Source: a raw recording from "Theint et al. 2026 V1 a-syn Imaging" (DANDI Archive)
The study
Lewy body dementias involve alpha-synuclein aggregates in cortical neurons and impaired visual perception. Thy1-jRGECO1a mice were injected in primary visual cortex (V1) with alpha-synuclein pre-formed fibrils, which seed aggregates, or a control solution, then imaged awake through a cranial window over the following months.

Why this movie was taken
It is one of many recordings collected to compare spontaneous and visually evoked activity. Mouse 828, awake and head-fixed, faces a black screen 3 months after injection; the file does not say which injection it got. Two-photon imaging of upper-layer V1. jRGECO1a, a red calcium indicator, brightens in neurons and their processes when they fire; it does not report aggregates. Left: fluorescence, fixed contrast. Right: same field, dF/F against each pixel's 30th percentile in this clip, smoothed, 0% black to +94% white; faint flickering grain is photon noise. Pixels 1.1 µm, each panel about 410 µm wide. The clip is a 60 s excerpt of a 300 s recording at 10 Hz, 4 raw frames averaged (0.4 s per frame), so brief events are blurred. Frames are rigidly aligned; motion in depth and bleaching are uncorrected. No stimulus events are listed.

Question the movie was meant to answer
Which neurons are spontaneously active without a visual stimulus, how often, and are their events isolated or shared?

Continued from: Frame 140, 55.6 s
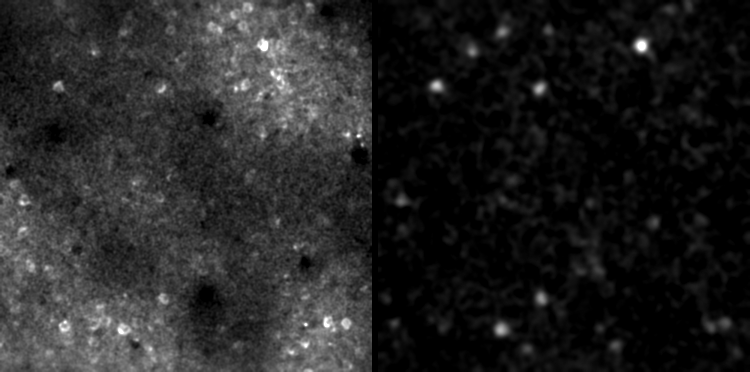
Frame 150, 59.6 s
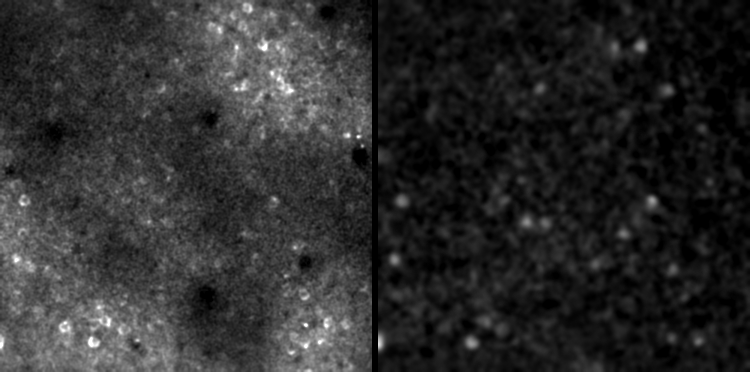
Two neurons peak together before the strongest firing winds down through another field-wide low, and the clip ends with weaker activity in many separated cells. At 56.0 s the distant soma is brighter than any other in the clip, about 1.5 times above its baseline, and the soma inside the dense patch is still very strong. The patch soma falls to moderate by 56.4 s and is lost by 56.8 s. The distant soma is still very bright at 56.4 s and moderately raised at 56.8 s. Each roughly halves per frame, slower than the indicator clears, so firing probably tapers off rather than stopping at once, and at different times in the two cells.

By 57.6 s the neuropil drops slightly below baseline, with the tissue texture unchanged. Against that low at 58.4 s, a neighbour about 20 µm from the earlier patch soma brightens; by 59.6 s the earlier soma is moderately raised instead, which suggests local handover.

At 59.6 s the haze is back up and scattered somata are raised in the patch, dim zone and opposite margin, probably under modest shared drive. Over this minute most strong bursts belong to single cells, with a few brief moments when separated neurons start together.

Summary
The jRGECO1a signal reports calcium entering excitatory V1 neurons as they spike, then being cleared, with a half-decay of about 110–180 ms in V1 of such mice (PMC6181368). A burst can therefore vanish between 0.4 s frames, and cells that stay bright have probably kept spiking. Without visual stimulation, recurrent input, thalamic drive and behavioural state probably sustain this firing. Activity stays sparse and shifts among neurons throughout the minute.

One soma at the dense patch's edge is strong at 0.0–0.8, 3.2–3.6, 23.6 and 34.0 s. A dim-zone neuron fires a train of bursts from 9.6 to 18.0 s and is quiet after about 20 s. The two most active cells appear in the second half: a soma beside the corner vessel (strong at 33.6, 42.0, 44.0–44.4, 46.8, 50.0 and 53.6 s) and a distant soma opposite it (44.0, 45.2, 46.4, 49.6, 54.8 and 56.0 s). A patch neuron fires repeatedly from 54.4 to about 56.4 s.

Between these events separated cells rise together, most clearly at 23.6, 28.8–30.0 and 54.8 s, and three neighbours at 48.4 s. The neuropil swings from about 7% below to 11% above baseline, with lows near 22.8, 34.0 and 40.8 s and a shallow one at 57.6 s. Around 30–32 s the pattern of visible cells shifts lastingly, so the two halves partly sample different neurons.

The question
The movie answers it partly. Which neurons: scattered somata across the field, best supported where one brightens while the haze stays low or falls (3.2–3.6, 30.8, 34.0, 52.8 and 55.2–55.6 s). How often: the edge soma has four strong episodes, the dim-zone neuron, corner-vessel soma and distant soma about six or seven each, some cells one, and many none. These are minimum counts, since events are blurred and cells may leave the plane; they are not spike rates.

Isolated or shared: both. Strong bursts are mostly single, and at most 8 of 120 active sites are up in one frame. Yet onsets cluster in time more than when each cell's events are shifted at random. Motion may add to the rises at 23.6 and 28.8 s, where the tissue texture changes a little, but not visibly to those at 48.4 and 54.8 s. With the injection unknown and no evoked trials, the clip cannot show any fibril effect or compare spontaneous with evoked activity.

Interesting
First, some cell combinations recur. Two dim-zone somata and one below the lower vessels, up to about 160 µm apart, rise together at 4.8, 10.0 and 12.4 s, and their traces correlate at 0.5–0.7, well above shifted data. They could belong to a loosely coupled ensemble, but a return to the same depth is not excluded, since all are seen mainly in the first half. Confidence is moderate that they co-vary, low that they are coupled. Volumetric imaging with a calcium-insensitive label across the full 300 s would separate these.

Second, the neuropil lows probably mark lulls in shared input or arousal. During them the tissue texture stays the same, and compact spots that hardly respond to activity dim less than the haze, which argues against a depth shift or dimmer illumination; blood-volume changes remain possible. V1 neuropil is coherent over at least 200 µm in other work (PMC5519560). Pupil, locomotion and local field potential recordings with a static fluorophore would test this.

Third, small compact spots at the margin beside the corner vessel, and one in the lower patch, stay bright with little dF/F change. They could be lysosomal indicator, known for jRGECO1a (PMC4846379, PMC6181368), or autofluorescent lipofuscin; they are not evidence of aggregates. Confidence is moderate that they are not firing. Spectral imaging and LAMP1 staining would identify them.

